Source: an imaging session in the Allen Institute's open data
# A ring of activity patterns in the visual cortex of a mouse that never answered

This mouse was meant to lick whenever a striped pattern changed orientation. It had 303 chances to earn water that way and took none. It ran for 93% of the hour, at a median of 29 cm/s, and licked almost only when water arrived for free. The session therefore shows primary visual cortex (V1) in an active animal that was not performing the task, with hundreds of changes free of licking and reward.

The main surprise is that an unchanging grating did not evoke an unchanging pattern of activity. For vertical stripes, the population held one pattern for a few seconds and then jumped to another, and all these patterns lay on a ring. The likeliest reason is that the neurons report exactly where the stripes fall on the retina, and that the eyes were moving. Yet the upper layers, which doubled their response when the orientation changed, reacted less to the jumps. If this reading is right, the circuit represents stripe position precisely while treating a new position as lesser news.

## The circuit and the experiment

Visual signals from the thalamus enter V1 mainly in layer 4 and pass up to layers 2 and 3, under the control of several kinds of inhibitory neuron. In this three-month-old female, excitatory and inhibitory neurons alike carried the calcium indicator jGCaMP8s, tethered to ribosomes to concentrate it in cell bodies. Two-photon imaging followed 2,840 neurons at 9.5 frames per second, in eight planes 400 µm wide and 47 to 322 µm deep. Judging only from depth and appearance, the top plane is layer 1, the next four are layer 2/3, and the lowest three are around layer 4, possibly reaching layer 5.

In this early training stage, a stationary grating appeared for 250 ms, followed by 500 ms of grey. It repeated many times and then turned by 90°. There were 4,806 flashes and 338 changes. The first five changes came with a free drop of water, as did one change after every ten misses.

The four gratings were rotations by 0°, 90°, 180° and 270°. By the usual convention, this gives two vertical and two horizontal patterns. I call the members of each pair twins: they share an orientation and should differ only in where the light and dark stripes fall, their spatial phase.

Response sizes below are percentage changes in fluorescence, mostly measured during running. Stray light from the screen confirmed that the stimulus and imaging clocks agree to about 20 ms. Neurons at the same spot in neighbouring planes were barely correlated, so double counting is not a concern.

## Neurons care where the stripes fall

At least one grating reliably raised fluorescence by 5% or more in 56% of neurons. The share rose from 15% at 84 µm to 83% at 282 µm. Large responses were sparse. On a typical repeated flash, 2.9% of neurons rose clearly above their noise, with a median rise of 58%, while 0.5% fell by the same margin. The median driven neuron gave such a response on only 7% of the flashes of its best grating, although smaller responses will have escaped notice. A tenth of the neurons supplied about half of the response to each grating.

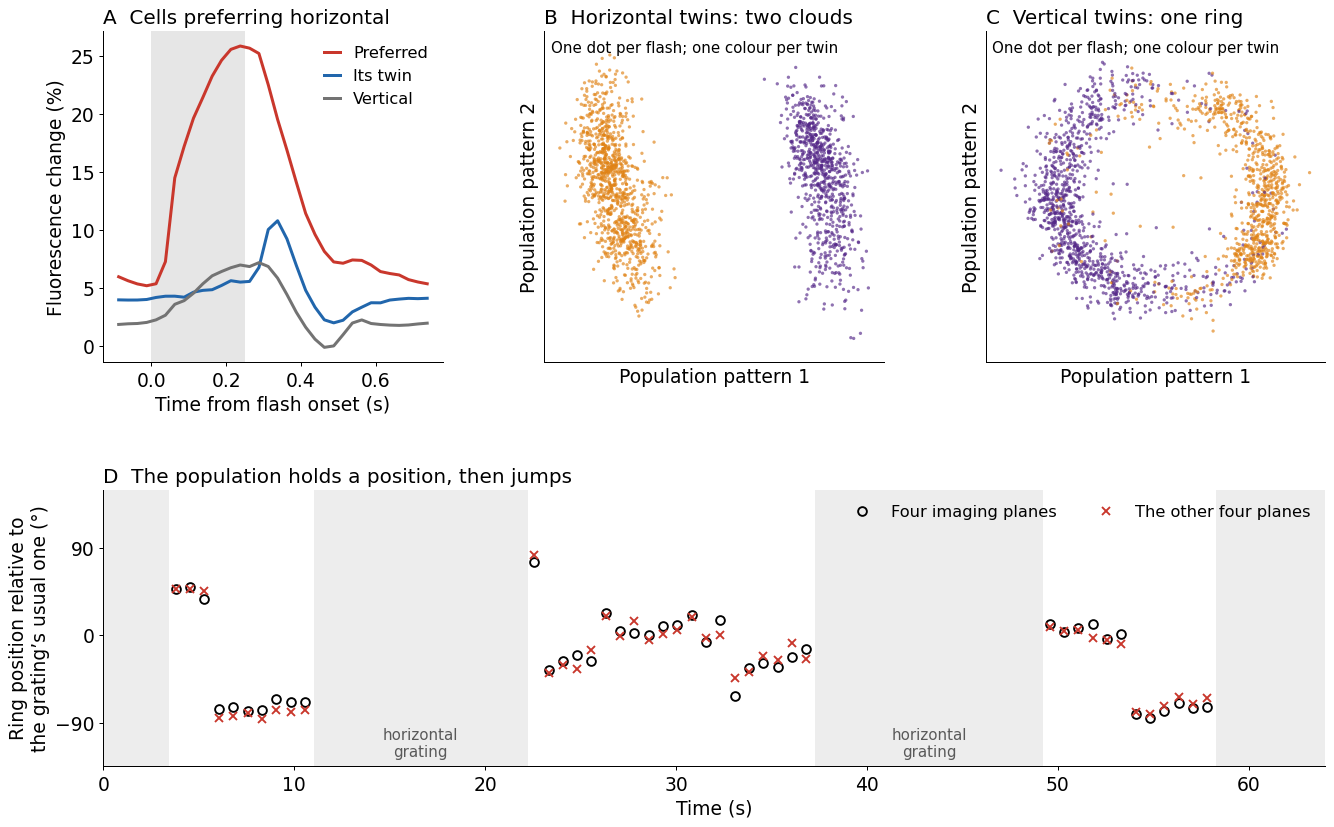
Orientation was a poor summary of what these cells preferred. The 726 neurons that favoured a horizontal grating began responding to it within about 50 ms (panel A; grey marks the flash). On separate trials, their median response to its twin was just 7% of the preferred response. That is less than the 27% evoked by vertical stripes. For 87% of these neurons, the twin was less than half as effective.

The twin excited them when it disappeared instead, with a peak about 90 ms after the screen returned to grey. This offset response was reliable in 23% of the cells, compared with 2% after the preferred grating and 3% after a vertical one.

This is the textbook behaviour of simple cells, whose receptive fields have separate zones for brightening and darkening. If the twin puts dark stripes where a cell wants light, then its removal supplies the brightening the cell prefers. Phase selectivity was strong in layer 2/3 as well as deeper, though weaker at 84 and 322 µm than in between. Each flash thus activates one set of neurons as it appears and a partly opposite set as it vanishes.

## Vertical stripes move the population around a ring

The two horizontal twins evoked two separate clouds of population activity (panel B), and could be told apart on every held-out flash. The vertical twins could be told apart on only 92%. Their responses spread around a hollow ring, centred on nearly opposite sides, 172° apart (panel C). Only 0.5% of flashes fell within the inner half of its radius.

Position on the ring was shared across the depth of the cortex. Two separate sets of four planes agreed on it, flash by flash, to a median of 5°. Shuffling flashes of the same grating raised the disagreement to 56°. Between consecutive flashes, the population moved less than 15° on 77% of occasions. On 14% it jumped more than 45°, about once every five or six seconds (panel D). When one set of planes jumped, the other confirmed it 99% of the time.

Single neurons were tuned to the ring. The 618 best-tuned cells each covered about a third of it, and their preferences spanned the whole circle, with almost no tendency for neighbours to agree. Among 252 neurons strongly driven by vertical stripes, the identity of the grating predicted a median of 11% of the flash-to-flash variance in held-out trials. Adding running speed and elapsed time gave 13%. Ring position, read from neurons in other planes, gave 32%. Once ring position was known, knowing which twin was on the screen added nothing.

Eye movements would explain all of this. Sliding a periodic pattern across the retina by one full cycle brings it back to its start, so phase-selective neurons must trace a circle. Sideways movements shift vertical stripes but leave horizontal stripes much the same. Head-fixed mice are known to make rapid, mainly horizontal eye movements (Current Biology, 2020, PMC7284311).

No eye record was available, so this remains an inference, but the rivals fit poorly. Brain movement should disturb both orientations alike. The ring was equally present in raw fluorescence, before any background correction. A fault in the display would not follow behaviour, yet jumps occurred on 43% of flashes at 10–20 cm/s and 9% at 30–40 cm/s. Much of what looks like shared noise in these neurons is probably an accurate report of a shifted retinal image.

## The change signal grows towards the surface

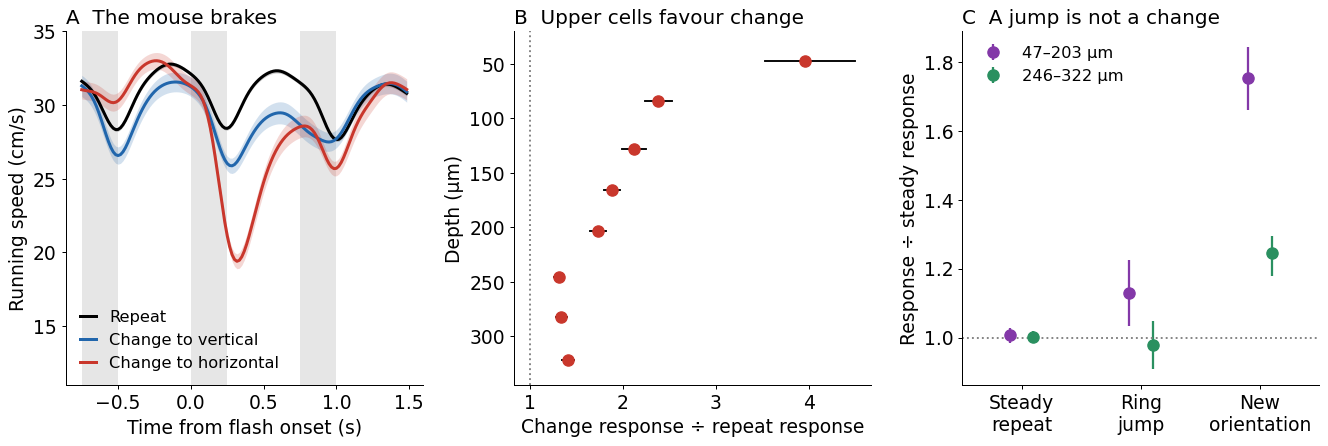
Although the mouse never licked for a change, its legs registered them (panel A). Every flash slowed it a little, by 2.5 cm/s on average. A change slowed it by 7.9 cm/s, with the minimum at 0.3 s, while sham changes at the same point in a trial slowed it by only 1.4 cm/s. Braking was stronger for changes to horizontal than to vertical, 11.1 against 4.6 cm/s, and it persisted all hour. The failure in the task was therefore not a failure to see. Whether the braking was an orienting reflex or an early learned response is unknown.

The cortex distinguished a change from a repeat within 75 ms, and the difference depended on depth (panel B). Neurons at 246–322 µm responded 1.3 to 1.4 times as strongly to the first flash of a new orientation as to later repeats. The ratio was 1.7 at 203 µm, 2.1 at 128 µm and 2.4 at 84 µm. It reached 4.0 among the 51 weakly responding cells of the top plane. Across the upper five planes it was 2.0, and the excess was gone by the second flash. Overall, 23% of neurons reliably preferred changes and 3% preferred repeats.

Braking did not produce this signal. At 166 µm and above, changes with little braking evoked a 5.9% response and changes with hard braking 5.7%, against 3.0% for repeats. For a given grating, larger responses went only weakly with harder braking (rank correlation 0.23).

The probable mechanism is adaptation that accumulates along the pathway. The input layer passes on each flash fairly faithfully, while synaptic depression or recruited inhibition further up discounts what has just been seen. This needs no knowledge of the task, and here it operated without a single earned reward.

## A jump around the ring counts for less than a new orientation

The jumps provide a natural test of what adapts. A jump of more than 90° around the ring replaced most of the active population. The patterns evoked by successive flashes then correlated at 0.08, compared with 0.37 when the position held and 0.03 across a real change. If neurons simply tired from their own firing, the freshly recruited cells should respond as they do to a change.

They did not. Relative to steady repeats at the same ring position, sharply tuned upper cells gained 9% when a jump recruited them and 44% when a change did. As a whole, the upper planes responded 75% more strongly to a change to vertical, but only 13% more strongly after a jump (90 jumps; 95% interval 3–23%; panel C of the figure above). The deep planes gained 24% from a change and nothing from a jump.

The size of this contrast depends on the measure, because activity was already raised just before the flash that revealed a jump. In inferred firing, the upper planes gained 83% from a change and 32% from a jump. In fluorescence with no pre-flash level subtracted, they gained 33% and 19%. The mouse also ran more slowly at jumps, 24 against 31 cm/s, and allowing for speed and elapsed time turns the 75% and 13% into 81% and 26%. The order was the same each time.

Adaptation thus seems to be partly shared among neurons of similar orientation and different phase. One candidate is inhibition that pools over stripe positions. Another is that the offset of each flash already exercises the cells of opposite phase. A signal accompanying eye movements could also damp the response. Any of these would help the upper layers flag changes in the world while discounting shifts of gaze.

## A change leaves a rebound in the grey

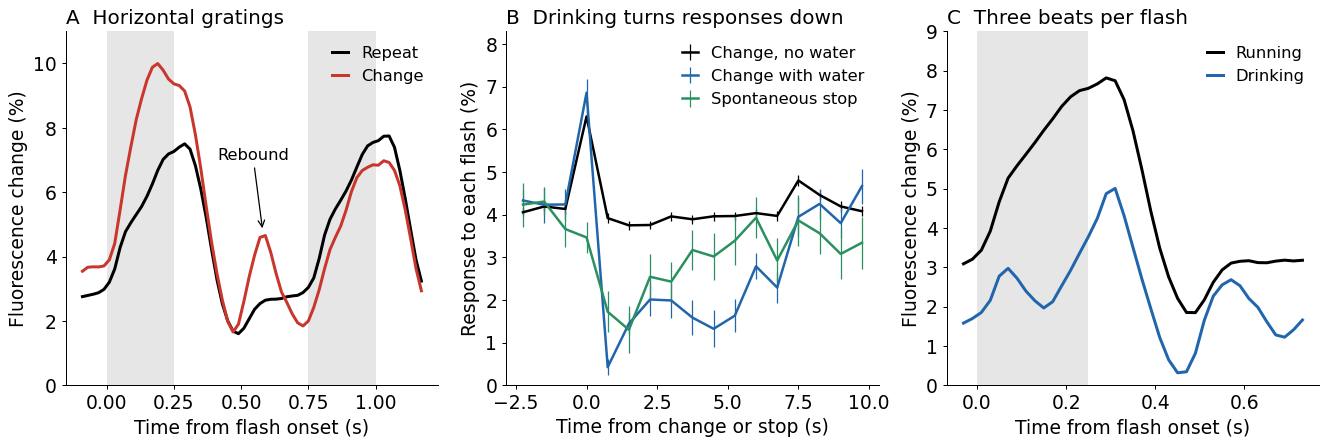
After a flash ended, population activity fell to a trough 0.47 s from flash onset. After a change to horizontal, it then rebounded to a peak at 0.59 s and fell to a second trough at 0.73 s, all while the screen was blank (panel A). The spacing corresponds to about 4 Hz.

Measured from troughs to peak, a rebound larger than that on 95% of repeats followed 61% of changes to horizontal, but only 23% of changes to vertical. It owed much to the pauses around it. After horizontal changes, inferred firing was only 6% higher than on repeats at the peak, but 41% lower in the second trough. The rebound appeared in every plane and was over three times larger at 322 µm than in layer 2/3, mainly because the troughs there were deeper.

Braking alone did not explain it: with similarly hard braking, it followed 78% of horizontal changes and 10% of horizontal repeats. It also faded while braking persisted, from 79% of horizontal changes in the first quarter hour to about 30% in the last. The two were related, however, since only about a third of horizontal changes with little braking produced one, and an accompanying blink cannot be excluded. The rebound was not a replay. Neurons that preferred one twin did not rebound more after that twin (correlation about −0.1).

Familiar stimuli are known to evoke oscillations near 5 Hz in mouse V1 (Journal of Neuroscience, 2021, PMC8018737). The rebound may be one cycle of a related rhythm, although here the changed stimulus evoked it far better than the repeated one. My guess is that a strong volley recruits strong inhibition, from which cortex and thalamus recover together. The difference between the two orientations is unexplained.

## Free water turns the circuit down

The 30 free drops after the warm-up came about two minutes apart. The mouse began licking roughly 0.4 s after a drop, slowed to about 7 cm/s and drank for some five seconds. Responses to the next three flashes fell to 34% of those after unrewarded changes, and took about eight seconds to recover (panel B of the figure above). A quarter of all neurons were reliably less active than after unrewarded changes, and 13% fell reliably below their own level before the drop. Only 2–4% became more active.

Running is known to amplify responses in mouse V1, and stopping explains much of this loss. In 19 spontaneous stops to a similar speed, responses fell to about half. Drinking went further, though. Inferred firing during flashes fell to 50% with water and to 82% in spontaneous stops. Between flashes, fluorescence fell from about 3% above baseline to 1.5% with water, and barely changed in spontaneous stops.

The response also changed shape (panel C). During running, activity built throughout each flash. During drinking it broke into three beats, at 0.07, 0.31 and 0.57 s. The first two follow the appearance and disappearance of the grating. The third comes with no further change on the screen and matches the timing of the rebound. A weaker version appeared when the mouse stood still without drinking.

The circuit probably loses the state-dependent drive that sustains its responses, and is left ringing to each visual transient. Reward, licking, pupil size and eyelid position cannot be separated here, so this should not be read as a reward signal.

## Forty superficial neurons fill the gaps together

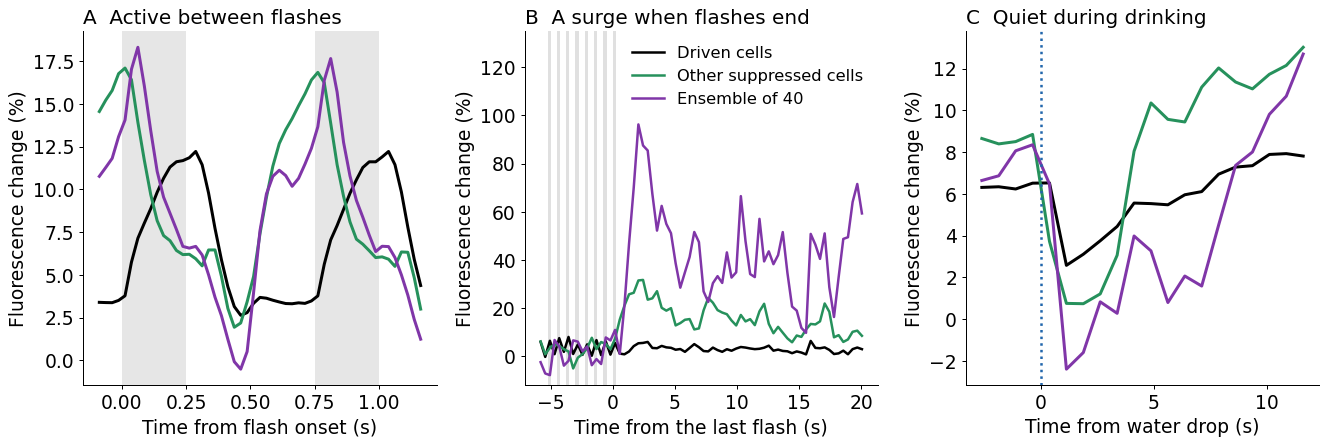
Some neurons worked in opposition to the stimulus. In 136 cells, 4.8% of the total, at least one grating lowered activity and none raised it appreciably. They were commonest in the deepest plane, at 15%. Their fluorescence climbed during the grey interval and dropped soon after the next flash began (panel A).

A partly overlapping group of 40 neurons, the core of a somewhat larger cluster, stood out because its members fluctuated together. Identified in the first half hour, they had a median pairwise correlation of 0.27 in the second, after the average visual response was removed. Other upper-layer pairs had 0.01. The coupling was still 0.25 between members more than 200 µm apart, which excludes local spill of light. Thirty-four lay between 84 and 166 µm, and their cell bodies were about a fifth smaller in area than those of other upper-layer cells. The group rose during the grey, peaked 70 ms into the flash and then fell. It was most active during slow running, averaging 13% at 10–20 cm/s, against 4% at rest and 7% above 30 cm/s.

When the flashes finally ended, these cells surged (panel B). Their fluorescence went from a task average of 9% to about 90%, peaking 2.2 s after the last flash, higher than at any time in the task. The mouse slowed at that moment, but similar slowing during the task brought the group to only 12%. Twenty-six of the 40 were more active over the closing 20 s than in any equally long stretch of the task, compared with 4% of other neurons.

This happened only once. The group averaged 44% over those closing seconds but only 13% in the 20 s before the session's first flash, although other cells were also dim then. The surge may therefore mark the break in the rhythm as much as a release from suppression.

Their depth, size and timing suggest VIP interneurons, inhibitory cells that mainly inhibit other inhibitory cells. In trained mice, VIP cells ramp up between familiar images and climb further when an image is omitted (eLife, 2020, PMC7043888). If these are the same cells, such ramping does not require successful performance. It could reflect either recovery from inhibition or expectation.

The identity is a guess, and one result counts against it. Reward activates most VIP cells across the cortex during early learning of an auditory task (eLife, 2022, PMC9683790). Here, water reliably suppressed 31 of the 40 and excited none (panel C), although stopping to drink may account for part of the fall.

## What this session adds

In this one mouse, V1 carried what is probably a precise code for stripe position, together with a signal for orientation change that strengthened towards the surface and was only partly triggered by jumps around the ring. The information needed for the task was present, and something in the brain was already using it to slow the legs. What was missing, whether through learning or motivation, was the link to licking. In the seconds after each free drop, when that link might be reinforced, the visual circuit was unusually quiet.

